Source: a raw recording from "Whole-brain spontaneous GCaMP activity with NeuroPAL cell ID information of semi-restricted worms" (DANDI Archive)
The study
Young adult C. elegans (NeuroPAL strain KDK92) were held semi-restricted in a microfluidic device while nearly all head neurons were imaged in 3D. The collection was made to record how spontaneous activity is distributed over identified neurons across the brain. Identities come from NeuroPAL colours in a separate image, not shown here.

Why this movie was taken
It is one recording of several, from animal 2308918_01, and was not chosen for what it shows. No stimulus is applied. Left: GCaMP in neuronal nuclei, brighter when calcium rises. Right: the same field in red, TagRFP-T, a calcium-insensitive reference showing where the nuclei are and how they move. Spinning-disk confocal; each frame is a maximum projection of 25 planes 1.5 µm apart, so nuclei at different depths can overlap. Pixels are 0.32 µm. The 200 frames cover 119.2 s (about 0.6 s apart), raw frames 1332-1531 of 1646; clip time starts at 0 s. Planes were lightly smoothed; contrast is fixed per panel (gamma 0.7). Motion and bleaching are not corrected; the picture may be rotated or mirrored. No neuron is labelled.

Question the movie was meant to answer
Without a stimulus, does GCaMP brightness change in any head nuclei, where and when, and can such changes be told apart from movement using the red channel?

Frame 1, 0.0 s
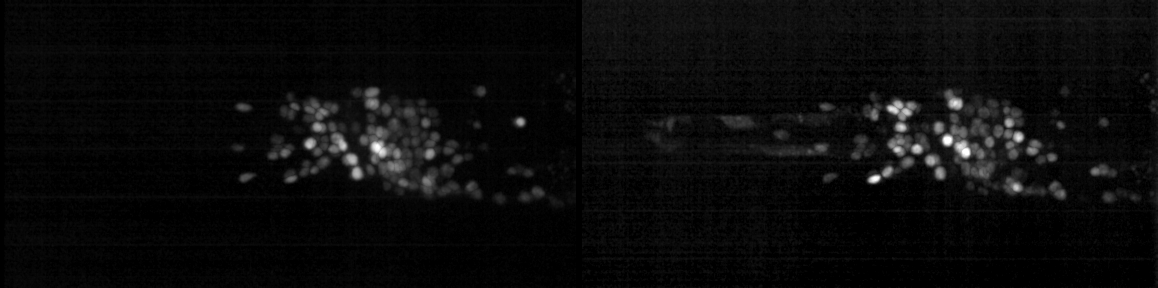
The head nervous system of a young adult worm is at work here: a small, largely invariant set of neurons packed into ganglia around the pharynx and the nerve ring. The nose probably lies toward the faint elongated tissue in the TagRFP-T panel. Behind it sits a looser anterior group of nuclei, then the dense lateral and ventral ganglia, and finally a trail of nuclei that probably enters the retrovesicular ganglion and ventral cord, which would mark the ventral side.

In other recordings, most worm neurons signal with graded potentials. Depolarisation opens voltage-gated calcium channels, and nuclear GCaMP follows the calcium rise with a delay of up to seconds. Even without a stimulus, command and motor circuits in such recordings switch between coordinated states linked to forward movement, reversal and turning. This experiment asks whether such internally generated activity appears here, with TagRFP-T as the check on movement.

At this moment, GCaMP brightness is uneven. A few nuclei in the central ganglion are brightest, but several are also bright in TagRFP-T, so expression or overlap could explain them. One isolated posterior nucleus is bright in GCaMP yet dim in TagRFP-T, making it a candidate for raised calcium, though unequal reporter expression could do the same. Only change over time can show activity.

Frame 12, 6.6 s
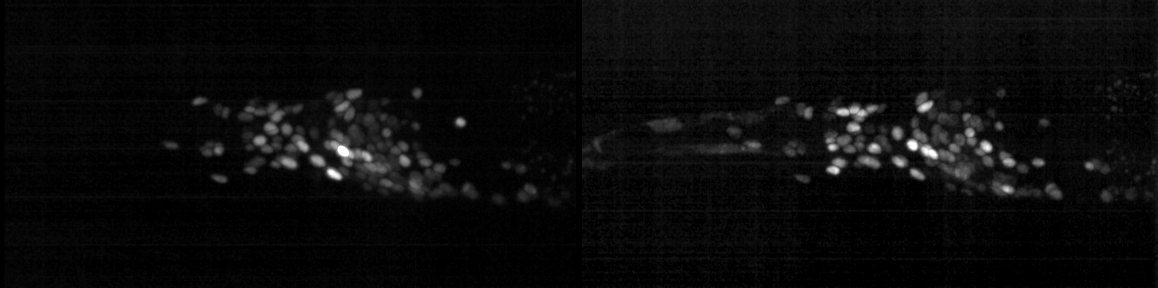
The worm is mainly moving its head here. After a small retraction by 1.2 s, the head pushes noseward, fastest until about 4 s and then slower. Body-wall muscle probably drives this, but the neurons commanding it cannot be picked out. Nuclei shift together in GCaMP and TagRFP-T, so displacement alone is not activity.

The movement also deforms the tissue. The anterior group draws away from the central ganglion, several nuclei lengthen, and the isolated posterior nucleus travels far forward while the ventral trail hardly moves. Extension combined with bending or some roll would explain this uneven slide, with the trunk perhaps partly held by the device.

One nucleus on the ventral edge of the central ganglion becomes brighter in GCaMP by 6.6 s without a matching TagRFP-T gain, so its calcium may be rising, though changed overlap remains possible. The isolated posterior nucleus stays bright in GCaMP while moving, which fits sustained calcium or unequal expression equally well.

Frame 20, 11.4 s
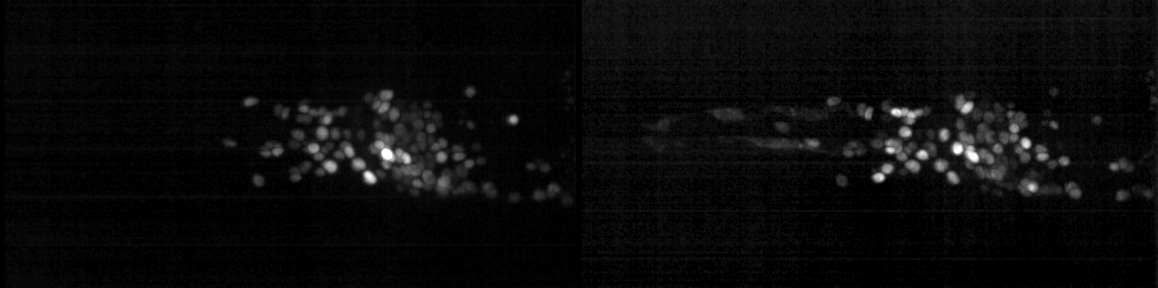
The worm now reverses its earlier push. The head barely moves until about 8.4 s, then draws back from the nose side, slowly at first and fastest between 10.8 and 11.4 s. Body-wall muscle shortening probably pulls it, but the head nuclei alone cannot separate a brief retraction from a true reversal.

The anterior group, central ganglion and isolated posterior nucleus travel back nearly together, while the ventral trail moves only about half as far or less. This fits bending or roll with a partly held trunk. Some stretched anterior nuclei look shorter and rounder by the end, as if the tissue strain is being released.

In other recordings, reversal is accompanied by calcium rises in command neurons such as AVA, yet no clear new GCaMP rise stands out here. The ventral-edge nucleus keeps the high GCaMP it reached by 6.6 s, at about one and a half times its TagRFP-T signal throughout, so its calcium rise appears sustained and not tied to the push that accompanied it. The isolated posterior nucleus also stays bright in GCaMP through both movement directions, which weakens a tight link to either.

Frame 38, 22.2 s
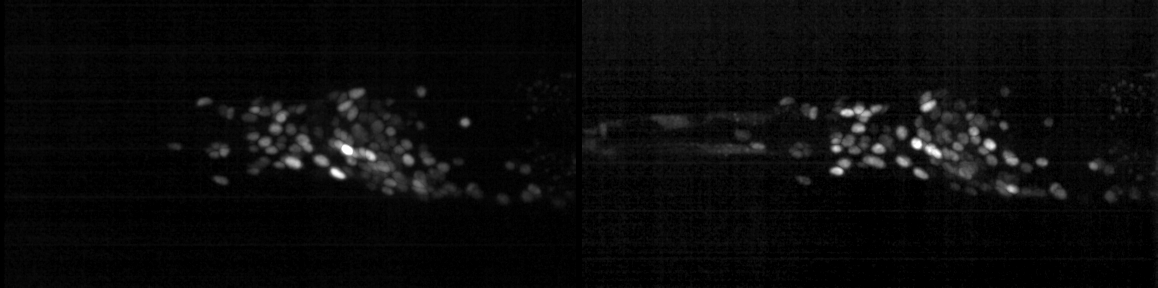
The worm finishes pulling its head back in two pulls, then pushes it forward. The central ganglion retreats to 14.4 s, springs about 10 µm noseward by 15.6 s, slips back again by 16.8 s, and then advances nearly 20 µm by 22.2 s, fastest at the start, presumably driven by body-wall muscle. This back-and-forth within seconds resembles exploratory pushing more than sustained locomotion, though the head alone cannot settle that.

The tissue is compressed and stretched along with the movement: anterior nuclei crowd together around 15-17 s, then several in the anterior and central groups lengthen along the body axis. The ventral trail again moves much less than the head, supporting a partly held trunk.

The ventral-edge nucleus looks bright in GCaMP throughout. Its brightness wavers with the turnarounds, but TagRFP-T wavers with it and their ratio hardly changes, so the neuron's calcium is probably sustained and the wavering comes from movement. The posterior member of the bright central pair, in contrast, has gained GCaMP gradually since the start while its TagRFP-T stays nearly level, so its calcium is probably still climbing. The isolated posterior nucleus looks dimmer in both channels, as a change of depth would produce. No coordinated, network-wide GCaMP switch accompanies the turnaround.

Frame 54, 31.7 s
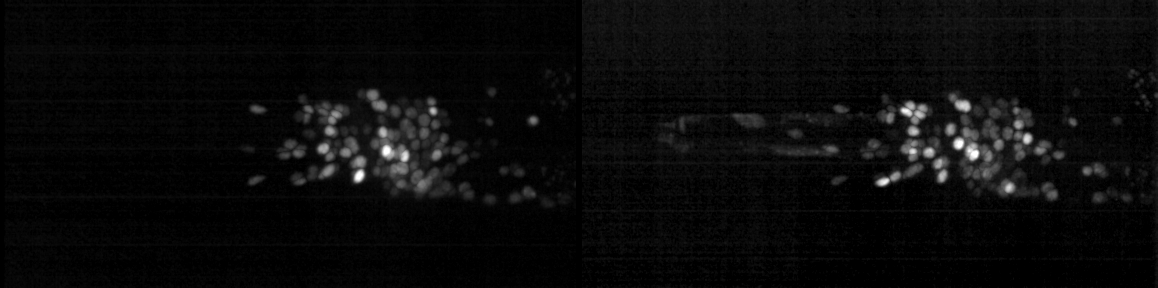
The worm bends its nose ventrally, and at least two of its head neurons raise their calcium during the bend. The TagRFP-T-labelled nose tissue curves toward the ventral-trail side from about 23 s, stays curved through 29.9 s and is straight again by 31.7 s, as ventral head muscle shortening and then releasing would produce. From about 25 s a small posterior dorsal nucleus brightens in GCaMP, roughly fivefold by 29 s, and a nucleus at the anterior edge of the central ganglion, just dorsal to the bright pair, follows and peaks near 30 s. TagRFP-T changes little in either, so neither movement nor overlap explains the rise.

Nuclear GCaMP lags calcium, so the neurons may have become active at or soon after bend onset. In freely moving worms SMDV, RMDV and RIV are more active in ventral than dorsal turns [PMC13246447]; these two could be such head-steering neurons, but one event and no identity cannot show it.

The head meanwhile shuttles within about 10 µm, retracting at the end, and the ventral trail hardly shifts. The ventral-edge nucleus loses about a third of its GCaMP by 30 s at steady TagRFP-T, a probable calcium fall opposite to the bend-linked rise, and largely recovers by 31.7-32 s.

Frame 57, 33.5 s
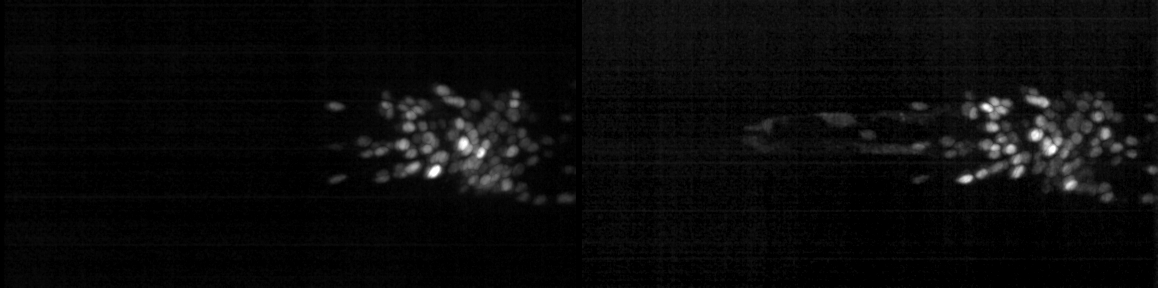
The worm abruptly pulls its head backward. It stays almost still until 32.3 s, then draws the central ganglion back roughly 25 µm, almost all of it between 32.9 and 33.5 s. Body-wall muscle probably drives so fast a shift, as a sharp withdrawal or the start of a reversal. The ventral trail now moves back too, by about two-thirds as much, so the trunk is less firmly held than earlier notes suggested.

Many nuclei look elongated or doubled in both channels at 32.9 s because the worm moves while the planes are being collected. Some of the stretching I read earlier as tissue strain could have the same origin.

The ventral-edge nucleus and the bright central pair stay bright in GCaMP through the withdrawal. The posterior dorsal and anterior-edge nuclei that brightened with the nose bend are still raised relative to TagRFP-T, although the nose has straightened, as slow decay of calcium or of the indicator would allow. No further rise is clear, but a command-neuron response could still lag or be hidden by overlap. The isolated posterior nucleus can no longer be followed confidently at the field edge, so its apparent loss says nothing about calcium.

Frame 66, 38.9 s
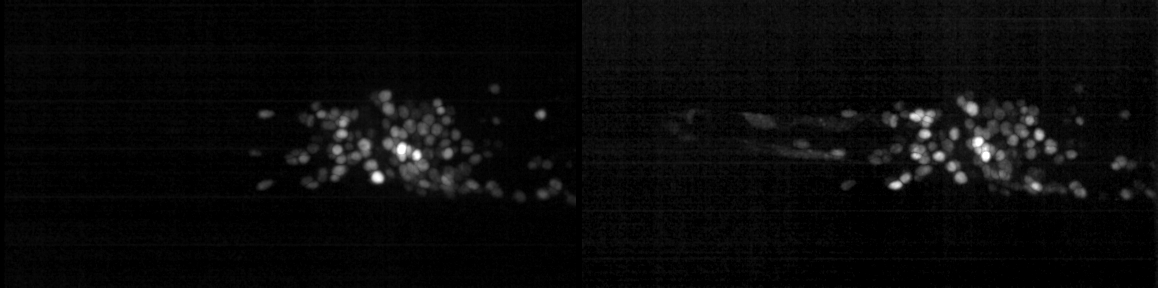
The worm finishes its withdrawal and then pushes its head forward again, swinging its nose from one side to the other. The head slips back several more micrometres by 34.7 s, advances until 37.1 s, pauses or slips slightly, then jumps roughly 10 µm noseward by 38.9 s. The TagRFP-T-labelled nose tissue curves ventrally at 35.3-35.9 s, straightens by 37.1 s and tilts dorsally by 38.3-38.9 s. Alternating contraction of ventral and dorsal head muscles would explain this, as in foraging-like head swings.

The ventral trail also comes forward, so the trunk again takes part. Several slanted, elongated nuclei become rounder after the final advance, suggesting relief of tissue strain.

The posterior dorsal and anterior-edge nuclei lose GCaMP relative to TagRFP-T as the nose straightens and tilts dorsally, so calcium that rose with the sustained ventral bend is now probably falling in both. The brief ventral curve at 35-36 s evokes no comparable new rise, which suggests that duration matters or that slow nuclear GCaMP blurs short events. The ventral-edge nucleus and central pair stay bright through both directions, favouring sustained calcium or high expression over movement-locked activity. A nucleus resembling the isolated posterior one re-enters at 38.9 s, bright in GCaMP and faint in TagRFP-T, so its earlier disappearance was probably just an exit from the field.

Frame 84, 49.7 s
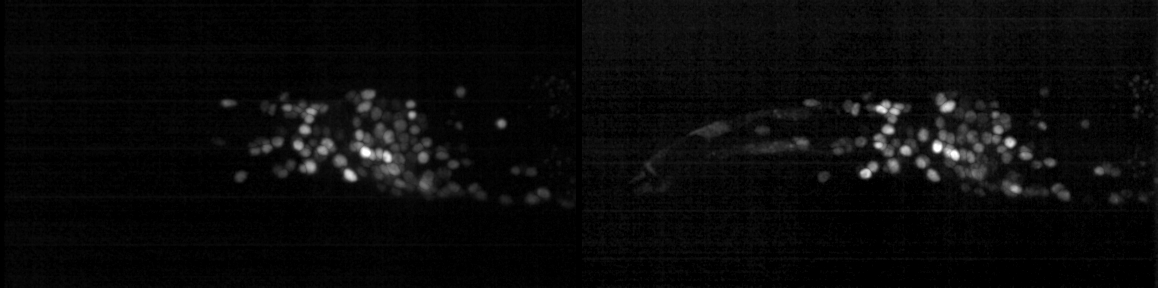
The worm works its head forward in steps, holds a ventral nose bend, and again raises calcium in the neurons that brightened with the last sustained bend. It slips back slightly by 40.7 s, advances about 10 µm by 42.5 s, pauses, gives back about 8 µm by 46.7 s and regains them, ending about 10 µm ahead of where it began. The TagRFP-T-labelled nose tissue bends ventrally by 43.7 s and stays bent through 49.7 s, as sustained ventral head-muscle shortening would explain.

The posterior dorsal and anterior-edge nuclei first keep fading, reaching a minimum near 44-45 s. GCaMP then climbs in both, starting at about 47 s, and by 49.7 s it has roughly doubled in the posterior dorsal nucleus at steady TagRFP-T. The rise again begins a few seconds after bend onset, so these neurons probably belong to, or are driven by, the circuit that holds the ventral bend.

The ventral-edge nucleus varies together in GCaMP and TagRFP-T, so it shows movement more than calcium; it, the central pair and the isolated nucleus remain bright. Fine specks entering posteriorly in both channels are probably autofluorescent gut granules, not active neurons.

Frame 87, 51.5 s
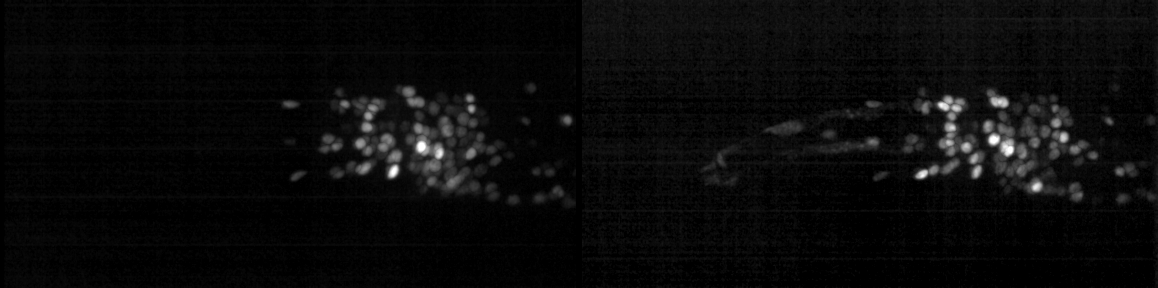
The worm now pulls its head back while keeping its nose bent ventrally, and the neurons that brighten with this bend stay active. The central ganglion retreats about 16 µm, starting gently by 50.3 s and moving fastest from 50.3 to 50.9 s. It is still moving at 51.5 s, so this may be another withdrawal or the start of a reversal. The TagRFP-T-labelled nose tissue stays curved throughout, so ventral head muscles are probably still shortened while the axial movement reverses.

The ventral trail moves back only about 2-5 µm, whereas the isolated dorsal nucleus travels about 20 µm. The tissue between central ganglion and trail therefore shortens, and the ventral-edge nucleus tips from one slant to the other, consistent with tissue shear or roll.

In GCaMP, the posterior dorsal nucleus is near its maximum and the anterior-edge nucleus is still climbing relative to TagRFP-T, so both follow the held bend and not the retraction. The ventral-edge nucleus looks brighter by 51.5 s, but its TagRFP-T gains even more, so tipping explains this better than calcium. No separate command-like GCaMP rise accompanies the retraction.

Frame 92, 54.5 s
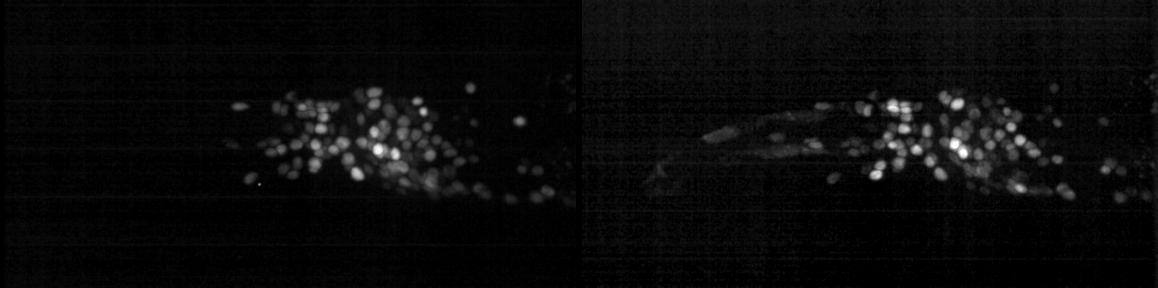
The worm ends its withdrawal and pushes forward again, so the retraction at 51.5 s was a brief slip rather than the start of a sustained reversal. The central ganglion retreats only a few more micrometres until 52.7 s, barely turns by 53.3 s, then gains about 15 µm noseward, fastest from 53.9 to 54.5 s. The TagRFP-T-labelled nose tissue remains curved ventrally through the turnaround, so the ventral head muscles probably stay shortened while the axial drive changes direction.

The isolated dorsal nucleus advances about as far as the central ganglion, but the ventral trail clearly less. The ventral-edge nucleus tips back to its former slant, supporting reversible tissue shear or roll.

The anterior-edge nucleus reaches a GCaMP peak at about 54.5 s and the posterior dorsal nucleus stays high, both at little-changed TagRFP-T. Their calcium thus outlasts a full retraction and push while the bend holds, which strengthens the link to bending over axial movement. The ventral-edge nucleus dims from 53.9 s as it tips, and TagRFP-T falls by a similar fraction, so this is an effect of orientation or depth. The central pair and isolated nucleus remain bright.

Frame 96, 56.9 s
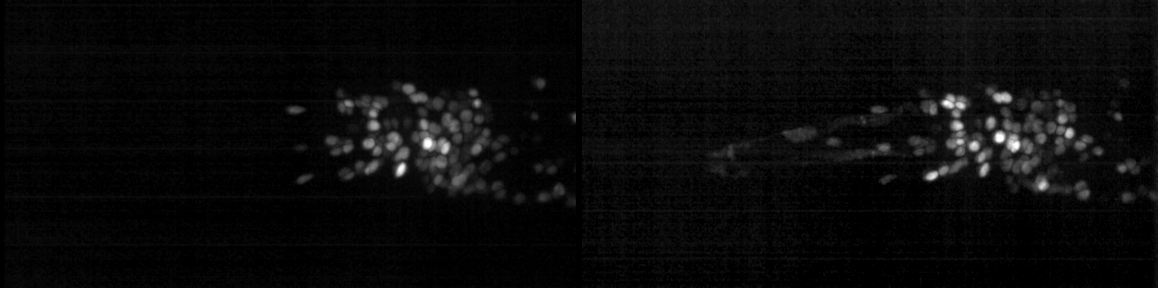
The worm pulls its head back again as its ventral nose bend relaxes. The central ganglion stays nearly in place until 55.1 s, then retreats about 15 µm by 56.9 s at a fairly steady pace, gentler than the earlier abrupt withdrawal. The TagRFP-T-labelled nose tissue is much straighter by 56.9 s, so ventral head muscle is probably lengthening while body-wall muscle shortens the neck.

The isolated dorsal nucleus moves back about 16 µm to the field edge, but the ventral trail only 2-5 µm. In the central pair, one nucleus resolves into two overlapping ones, which supports roll or shear.

The posterior dorsal and anterior-edge nuclei begin to lose GCaMP relative to TagRFP-T toward the end of this interval, as the bend opens. Their calcium is probably starting to fall, which repeats the order seen after the earlier sustained bend. The ventral-edge nucleus brightens as the head draws back, but its TagRFP-T brightens by a larger fraction, so the change follows tipping and overlap and gives no evidence of a calcium rise with retraction. The central pair stays bright.

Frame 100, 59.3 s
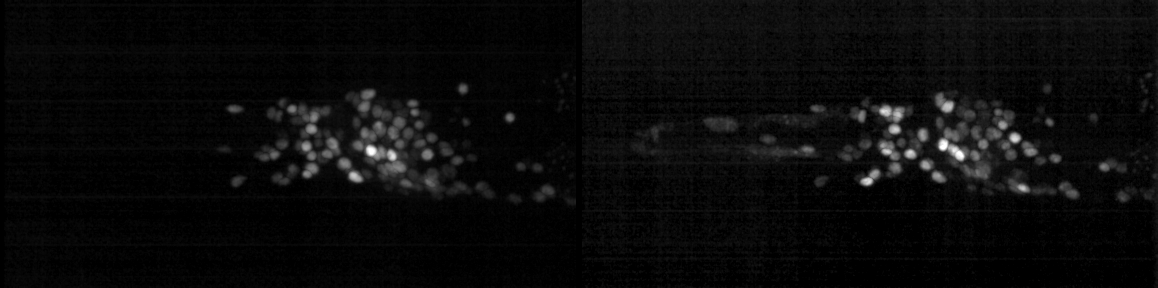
The worm ends its retraction and pushes forward again, straightening its nose first. The TagRFP-T-labelled nose tissue swings dorsally into line by 57.5 s while the central ganglion holds still, so the ventral head muscle probably finishes relaxing before body-wall muscle drives the advance. The ganglion barely moves until 58.1 s, then gains about 15 µm noseward by 59.3 s, still speeding up.

The isolated dorsal nucleus advances nearly 20 µm and the ventral trail only about 5 µm. A gap opens between the anterior and central groups, and the ventral-edge nucleus tips to its opposite slant, again suggesting reversible shear or roll.

As the nose straightens, GCaMP keeps falling in the posterior dorsal and anterior-edge nuclei, the former to little more than half its recent peak by 59.3 s, while TagRFP-T stays level. This second fall after a sustained bend supports calcium that follows ventral bending with a lag of seconds. The ventral-edge nucleus dims as the push begins, but TagRFP-T dims with it, as in the preceding turnarounds, so its cycling since about 50 s is mainly tipping and overlap. The central pair remains bright, and no network-wide GCaMP switch appears.

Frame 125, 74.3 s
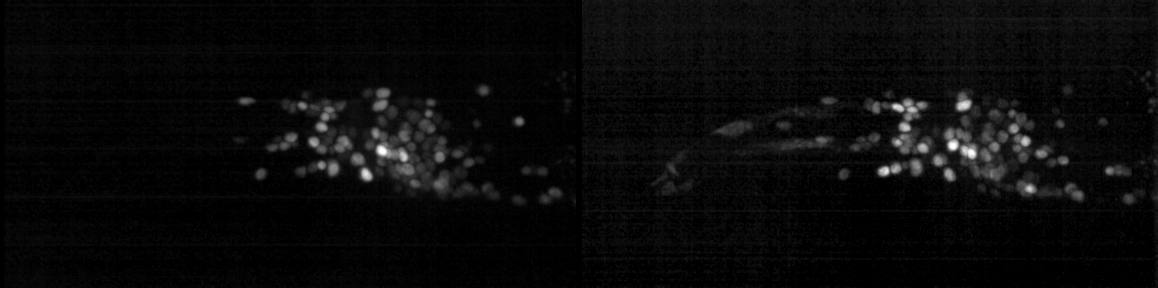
The worm makes smaller back-and-forth movements, then bends its nose ventrally and holds it there. The central ganglion retreats about 10 µm by 64.1 s, advances roughly 13 µm by 67.1 s and slips back again by 69.5 s, with only a few micrometres of shuttling afterward. The TagRFP-T-labelled nose tissue tilts slightly dorsally around 64 s, curves ventrally between 67.1 and 69.5 s and stays curved through 74.3 s, so ventral head muscle probably remains shortened while axial drive weakens.

The isolated dorsal nucleus again moves much farther than the ventral trail. With the bend, nuclei in the dorsal anterior cluster rearrange and another becomes visible beneath them in TagRFP-T, supporting bending with some roll.

The posterior dorsal and anterior-edge nuclei sink to a GCaMP minimum near 68 s with the nose straight or tilted dorsally. Both then rise from about 71-73 s, a few seconds into the new bend, and the posterior dorsal nucleus has roughly doubled by 74.3 s at steady TagRFP-T. This is the third sustained bend to be followed by the same two neurons. The ventral-edge nucleus is brighter when retracted, but TagRFP-T varies with it, so no calcium change need be involved.

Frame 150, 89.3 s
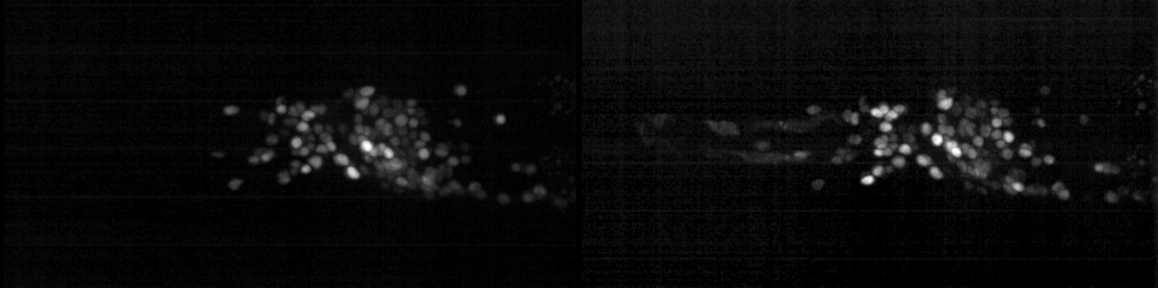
The worm releases its held ventral nose bend while jerking its head back and forward. The TagRFP-T-labelled nose tissue stays curved through about 77 s, opens from 78 s and is straight by about 80 s, as expected if ventral head muscle relaxes. During this release the central ganglion retracts nearly 20 µm between 78.5 and 80.3 s and springs back as far by about 82 s. A smaller retraction of about 12 µm follows by 84.5 s and an equal advance by 86.9 s, after which the head nearly stops. Straightening is complete before the forward spring, as near 57 s, so bending and axial drive appear partly separable.

The isolated dorsal nucleus again moves more than the ventral trail, and the ventral-edge nucleus tips with each swing, repeating reversible shear or roll.

The posterior dorsal nucleus reaches a GCaMP peak near 77 s and the anterior-edge nucleus near 79-80 s. Both then fade to well under half of peak by 89.3 s with the nose straight, at steady TagRFP-T. Their calcium has thus risen and fallen with each of three sustained ventral bends, a repetition that movement does not explain. The ventral-edge nucleus keeps a nearly constant ratio to TagRFP-T, and the central pair stays bright.

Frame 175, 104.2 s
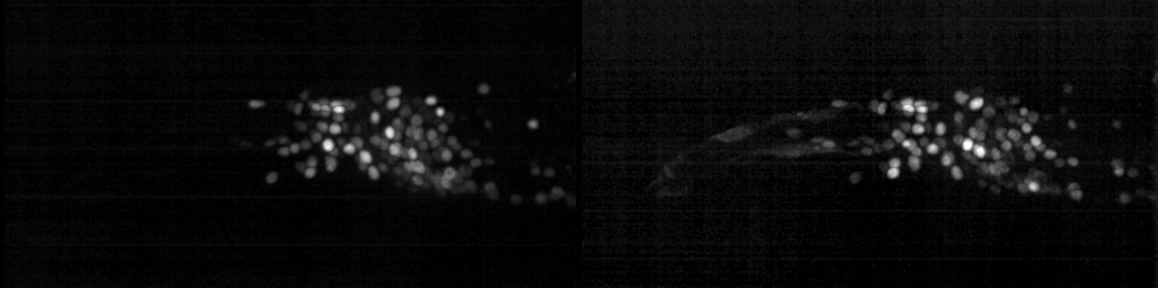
The head nervous system now shifts its calcium pattern across many neurons while the worm holds a new ventral nose bend. The TagRFP-T-labelled nose tissue curves at about 93 s and stays curved through 104.2 s. The central ganglion draws back about 8 µm by 97.0 s and creeps back roughly 5 µm more, so the bend leads the pull, as sustained ventral head-muscle shortening would explain. Two ventral anterior nuclei swing from slanted to stacked, suggesting bending or roll.

The posterior dorsal and anterior-edge nuclei rise in GCaMP from about 96-97 s, a few seconds after bend onset as in the three earlier bends, and the anterior-edge nucleus becomes brighter than in any of them.

This time other neurons change too. From about 97-99 s a ventral anterior nucleus nearly doubles in GCaMP and the nucleus beside the ventral-edge one rises by about half. The ventral-edge nucleus and the front member of the central pair fall to about half, although the latter keeps strong TagRFP-T. Opposite, seconds-long changes at nearly steady TagRFP-T cannot come from displacement or bleaching. They indicate a coordinated change of network state that goes beyond the bend, in the manner of the antagonistic motor states known from other recordings [PMC13661047].

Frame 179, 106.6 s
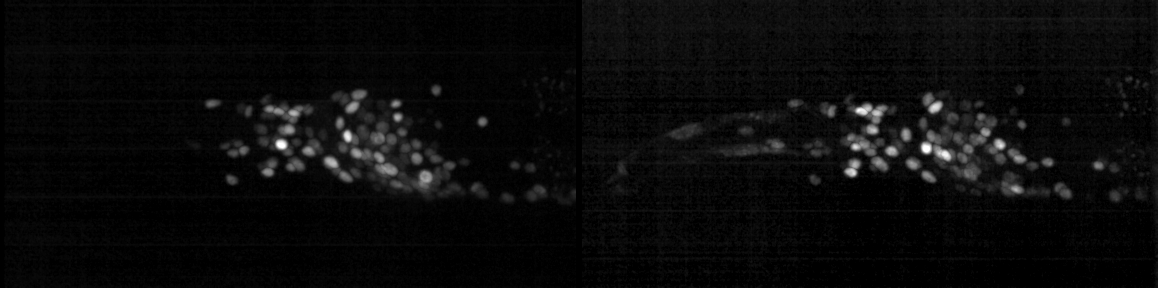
The worm pushes its head forward again without releasing its ventral nose bend, while the change of network state continues. The central ganglion gains about 12 µm noseward, roughly half of it by 104.8 s and the rest in smaller steps. The TagRFP-T-labelled nose tissue stays curved throughout, so ventral head muscle probably remains shortened while body-wall muscle drives the advance. Near 57 s and 80 s straightening came before the push; here it does not, so straightening is not required.

The isolated dorsal nucleus moves about 15 µm and the ventral trail only about 3 µm, and ventral nuclei of the central ganglion tip and lengthen, again suggesting shear or roll.

In GCaMP, the ventral anterior nucleus keeps brightening through the push and the anterior-edge nucleus peaks near 105 s, while the ventral-edge nucleus and the front member of the central pair keep dimming. A ring-like nucleus at the rear ventral edge joins in, nearly doubling in GCaMP within this interval at weak, nearly steady TagRFP-T, so its calcium is probably rising. The posterior dorsal nucleus starts to fade although the bend persists, so it does not simply report posture. Because the changes run on through the turnaround, they belong to a slower network process than the push itself.

